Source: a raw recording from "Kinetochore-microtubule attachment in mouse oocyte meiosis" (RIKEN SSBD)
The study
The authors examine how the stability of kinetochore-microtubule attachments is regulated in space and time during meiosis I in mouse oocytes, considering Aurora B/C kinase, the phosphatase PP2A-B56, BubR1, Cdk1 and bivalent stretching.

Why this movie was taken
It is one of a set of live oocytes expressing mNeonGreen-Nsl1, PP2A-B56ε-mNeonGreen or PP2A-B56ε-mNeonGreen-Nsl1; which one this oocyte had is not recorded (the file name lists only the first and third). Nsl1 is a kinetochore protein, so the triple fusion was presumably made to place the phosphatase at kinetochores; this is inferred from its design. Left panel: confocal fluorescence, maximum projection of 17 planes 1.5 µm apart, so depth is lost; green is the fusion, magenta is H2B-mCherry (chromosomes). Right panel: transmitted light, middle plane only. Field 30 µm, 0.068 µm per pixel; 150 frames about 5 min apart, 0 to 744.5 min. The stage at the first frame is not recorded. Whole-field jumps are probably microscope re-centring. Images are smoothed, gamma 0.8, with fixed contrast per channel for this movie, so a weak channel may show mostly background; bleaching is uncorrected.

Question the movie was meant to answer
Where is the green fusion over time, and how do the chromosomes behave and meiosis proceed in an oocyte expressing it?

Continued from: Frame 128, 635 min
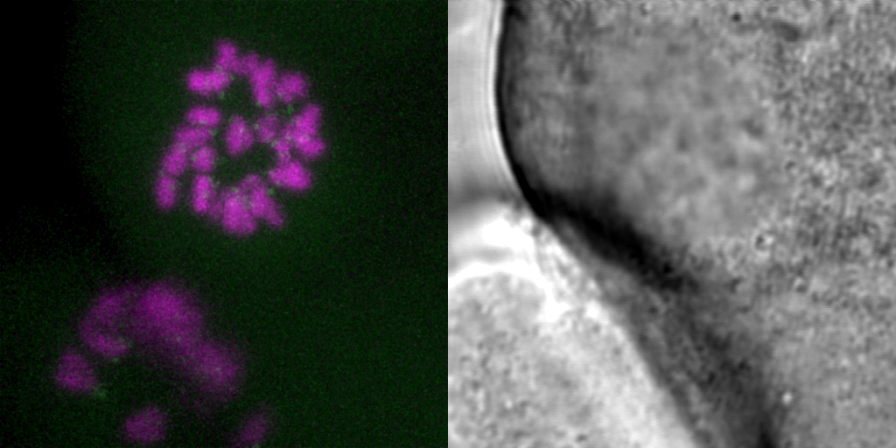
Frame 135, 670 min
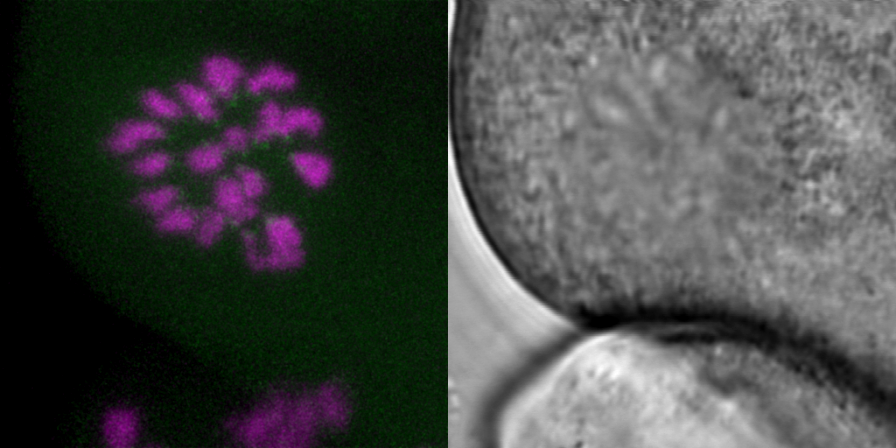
The oocyte remains in prometaphase II, and its dyads have opened into a rosette that is probably organised around a central microtubule mass. The set widens from about 11–13 µm to nearly 15 µm by 645 min, then barely grows, so a short phase of outward pushing seems to give way to a rough balance of forces. Most outer dyads point radially, with fusion dots often on their inner ends, fitting arms pushed outward while centromeres stay near microtubules; a few dyads remain inside. This strengthens the earlier reading of the ring.

The lowest dyads shift apart from their neighbours by 660 min, leaving the ring open there. The granule-poor zone stays rounded and gains a fine, partly radiating texture, but no clear spindle axis appears. An end-on view of a forming plate remains possible, since sister kinetochores would then overlap along the viewing axis.

The oocyte–polar body boundary keeps turning, so rolling contributes, and most polar body chromatin nears the field edge, still condensed.

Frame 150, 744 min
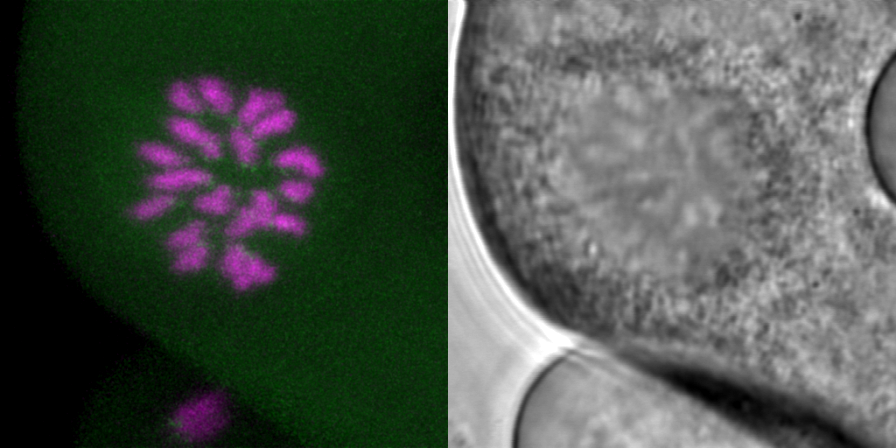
The oocyte's dyads have drawn into a more compact, regular rosette, probably a metaphase II plate forming and seen nearly end-on. The set narrows from about 15 µm to 12–13 µm across, mostly by 720 min, while its other dimension stays near 14–15 µm. The crowded lower dyads separate and rejoin its outline, and by 730 min roughly 20 bodies are spaced almost evenly. The granule-poor zone becomes a rounder, better-bounded disc with radial texture. Together these favour the end-on reading over lingering prometaphase, although depth is lost and rolling could contribute.

Weak fusion dots remain mostly at inner ends, so the fusion probably stays at kinetochores, but sister bi-orientation cannot be judged from this angle. Its cytoplasmic signal keeps rising, by roughly half to two-thirds, as expected if the oocyte makes the fusion faster than it loses it, though a change in imaged depth could contribute.

Sister chromatids do not separate before the movie ends. Unfertilised mouse oocytes normally arrest at metaphase II through Emi2 restraining APC/C; this oocyte appears headed there, but arrest itself is unproven. The polar body chromatin still in view is a condensed clump.

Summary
Meiosis I halves the chromosome number by pulling homologues apart while sister chromatids stay joined. This oocyte begins in prophase I arrest, its nucleus intact. The nucleus breaks down between 55 and 65 min, probably as Cdk1 activity rises, and the chromatin resolves into bivalents. Until about 260 min, bivalents shift around open spaces, consistent with an unlabelled microtubule mass pushing and pulling them. They then share an axis as a bipolar spindle probably forms. Congression by 290 min is incomplete, and bivalents stray until anaphase, some while apparently stretched.

Bivalents are whole at 515 min, splitting at 520 min and fully parted by 525 min, and a membrane edge separates oocyte from polar body by 530 min. The retained chromosomes pack together by 560 min without forming a visible nucleus, then loosen by 610 min and resolve into dyads. By 730–744 min these form a rosette, probably a metaphase II plate seen near end-on. No sister separation is seen, fitting the usual arrest without proving it.

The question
The movie answers this partly. Before nuclear breakdown, the fusion gathers in chromatin-associated bodies and patches, many along the nucleolar rim (0 min). Most of this signal then disperses, beginning between 55 and 60 min, before the nucleolus has gone. Weak dots at bivalent edges (170 min) and opposite ends (340 min) are probably kinetochores, and weaker dots persist in meiosis II (744 min). Diffuse cytoplasmic fusion fades from about 175 min, is near the display floor at 375–520 min, then recovers; the kinetochore dots outlast the low point. Two sibling oocytes show brighter dots at bivalent ends, supporting the kinetochore reading.

The course of meiosis is clearer: scattered bivalents (170 min), stretched but incompletely aligned ones (340 min), polar body formation by 530 min, a compact retained set (560 min) and a dyad rosette (744 min). Meiosis I therefore completes, roughly 7.5 h after breakdown. One sibling also divides, but another had not by 891 min, so outcome varies within this mixed set. The unidentified fusion, absence of an identified control and unlabelled microtubules prevent conclusions about phosphatase action, attachment stability or segregation accuracy.

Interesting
1. Stretch and alignment come apart. The narrow bivalent stays elongated off the equator (300–340 min), and at 510 min, just before anaphase, two staggered bivalents have dots at opposite ends. Tension-bearing attachments may satisfy the checkpoint without a tight plate, which fits the weak checkpoint response to a few misaligned bivalents in other mouse oocytes [PMC3898714]. Confidence is moderate; test with three-dimensional kinetochore tracking, cold-stable microtubules and Mad2 imaging, comparing known constructs.

2. The fusion forms bright nuclear bodies that vanish around nuclear breakdown. Two siblings have similar bodies, but a third shows almost no nuclear fusion and only later gains dots on its bivalents, so the bodies may depend on construct or expression. They may be overexpressed protein gathered at chromocentres, or a prophase centromere pool. The disappearance is clear, its meaning uncertain; titrate expression, stain endogenous Nsl1, B56ε and CREST antigens, and measure turnover by FRAP.

3. Cytoplasmic fusion signal falls through prometaphase I, stays near the display floor until anaphase, and then rises from about 560 min to near its starting level by 744 min, despite uncorrected bleaching. A sibling that never divides shows a similar fall and rise, so leaving meiosis I is not required for it. A timed change in translation or turnover could explain it, as could imaging depth. Confidence in the change is moderate, in its cause low; test with a co-expressed inert fluorophore, cycloheximide and proteasome inhibition in dividing and metaphase I-arrested oocytes.

